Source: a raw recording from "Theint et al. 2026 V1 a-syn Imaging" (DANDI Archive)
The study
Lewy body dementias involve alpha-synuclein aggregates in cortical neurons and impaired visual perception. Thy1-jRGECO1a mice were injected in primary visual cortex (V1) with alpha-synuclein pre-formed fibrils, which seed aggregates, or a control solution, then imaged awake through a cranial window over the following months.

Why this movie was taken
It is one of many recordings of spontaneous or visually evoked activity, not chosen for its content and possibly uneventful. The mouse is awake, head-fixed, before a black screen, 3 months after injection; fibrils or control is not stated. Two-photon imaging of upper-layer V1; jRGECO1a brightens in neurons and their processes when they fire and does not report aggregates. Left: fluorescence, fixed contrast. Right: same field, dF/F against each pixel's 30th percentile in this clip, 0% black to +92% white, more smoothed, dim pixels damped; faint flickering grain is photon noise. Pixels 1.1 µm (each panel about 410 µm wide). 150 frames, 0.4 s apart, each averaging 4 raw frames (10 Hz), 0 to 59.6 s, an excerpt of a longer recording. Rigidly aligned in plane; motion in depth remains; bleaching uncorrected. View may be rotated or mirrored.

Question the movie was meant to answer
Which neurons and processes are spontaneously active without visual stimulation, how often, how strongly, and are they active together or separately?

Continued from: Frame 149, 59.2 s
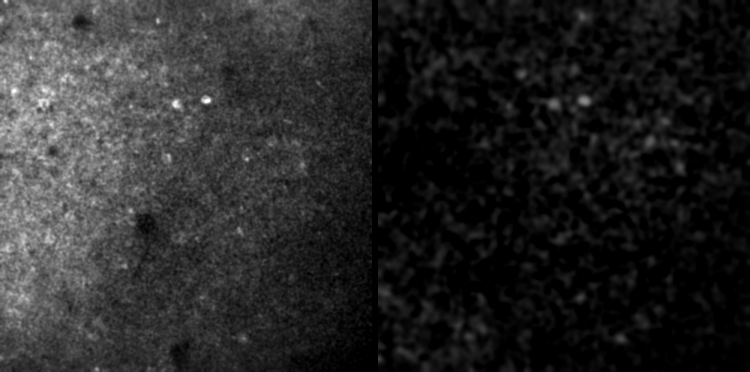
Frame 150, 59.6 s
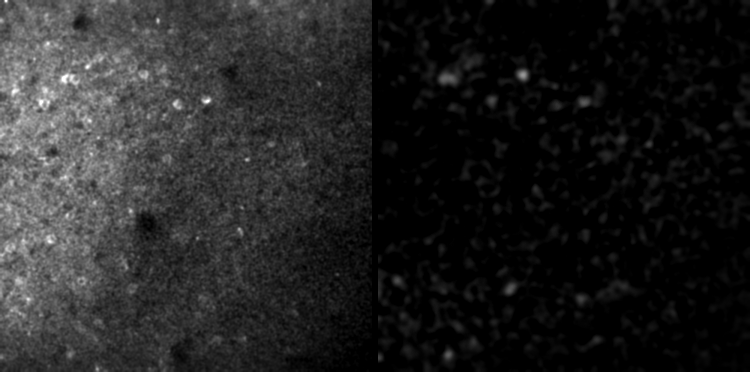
The upper-field pyramidal neuron that led at 59.2 s now declines, strengthening the case for a small, brief calcium entry. Its dF/F falls by about half while its soma stays in view, as clearance would leave it. Its partner also fades but remains a distinct ring, so they may have shared a small event. Both fall as the neuropil sinks just below its usual level, the triangular neuron's ring staying in view near baseline.

Another soma, about 50 µm from the partner, becomes the strongest in dF/F. It was already raised at 58.8 s and dipped at 59.2 s, so a second short burst is plausible, but only its first frame is seen. The same applies to a closely spaced pair near the triangular neuron.

The clip ends without these cells' decay. Overall, it supports sparse, mostly separate bursts with occasional overlap. They become more frequent when the neuropil brightens, yet no moment recruits more than a small minority of the cells.

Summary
Pyramidal neurons in upper-layer V1 fire spontaneously, probably driven by recurrent, thalamic and arousal-related input. Each burst admits calcium that brightens jRGECO1a; the average transient rises within 0.4 to 0.8 s, then falls to half after 0.4 s and a quarter after 0.8 s. Most cells stay near baseline while a few take turns. The soma beside the small vessel burst near 4.0 and 23.4 s, and its triangular neighbour at 19.2 to 20.0, 46.8 and 55.6 s. One cell beyond the central vessel burst at 10.4, 12.0, 16.4, 26.4 and 37.2 s, and a lower soma at 0.4, 4.4, 8.0 and 25.2 s. Distant cells sometimes overlapped, as at 8.4, 32.0 and 41.6 s, and the network was nearly silent at 15.2, 29.2, 40.4 and 49.2 s. The neuropil brightened together by several per cent, to as much as 13% above baseline, for example at 1.6, 10.0, 43.6 and 58.8 s. Tissue structure outside active cells stayed the same throughout and steady bright points did not follow these rises. Brief shared input therefore explains them better than motion in depth or a change in illumination, and bursts were more frequent during them.

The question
Largely. A sparse set of pyramidal somata is active: 49 sites showed a rise above 60% of their own baseline, 38 of them once and 11 two to four times. On average 1.7 somata peaked per 0.4 s frame, and never more than 12 of 158 candidate sites were above 30% together. The strongest reach the +92% display ceiling, hiding true amplitudes. Firing is mainly separate: correlation between sites averages near zero beyond 40 µm and about 0.08 at 10 to 20 µm. It is not fully independent, because peaks cluster slightly more than chance and rise from 0.8 per frame when the neuropil is dimmest to 2.8 when it is brightest. Point-like structures were mostly steady, perhaps lysosomal sensor; active processes were not resolved singly. With treatment unstated, nothing here bears on alpha-synuclein.

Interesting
First, brief field-wide neuropil rises recur irregularly and accompany more somatic bursts. In mouse V1, neuropil fluctuations are coherent over at least 200 µm (PMC5519560), and in these mice the sensor halves in under 0.2 s (PMC6181368), so they could be volleys of shared input. I am fairly confident they are not depth shifts, less so of the source, and movement could trigger them. Pupil, running and a calcium-insensitive channel would test this.

Second, the triangular neuron and a soma about 24 µm away rise together at 19.2, 46.8 and 55.6 s, with the soma beside the vessel weakly joining. They could share input or be connected. Confidence is moderate, since the pair was picked from many. The full recording would show whether their correlation persists.

Third, one upper-field soma, the right member of the closely spaced pair, looks compact and filled through much of the clip and stays raised from about 8.8 to 12.8 s. Sustained firing, or sensor stored in lysosomes beneath a modest response, could explain it. Confidence is low; depth stacks and lifetime-based calcium measurement would help.

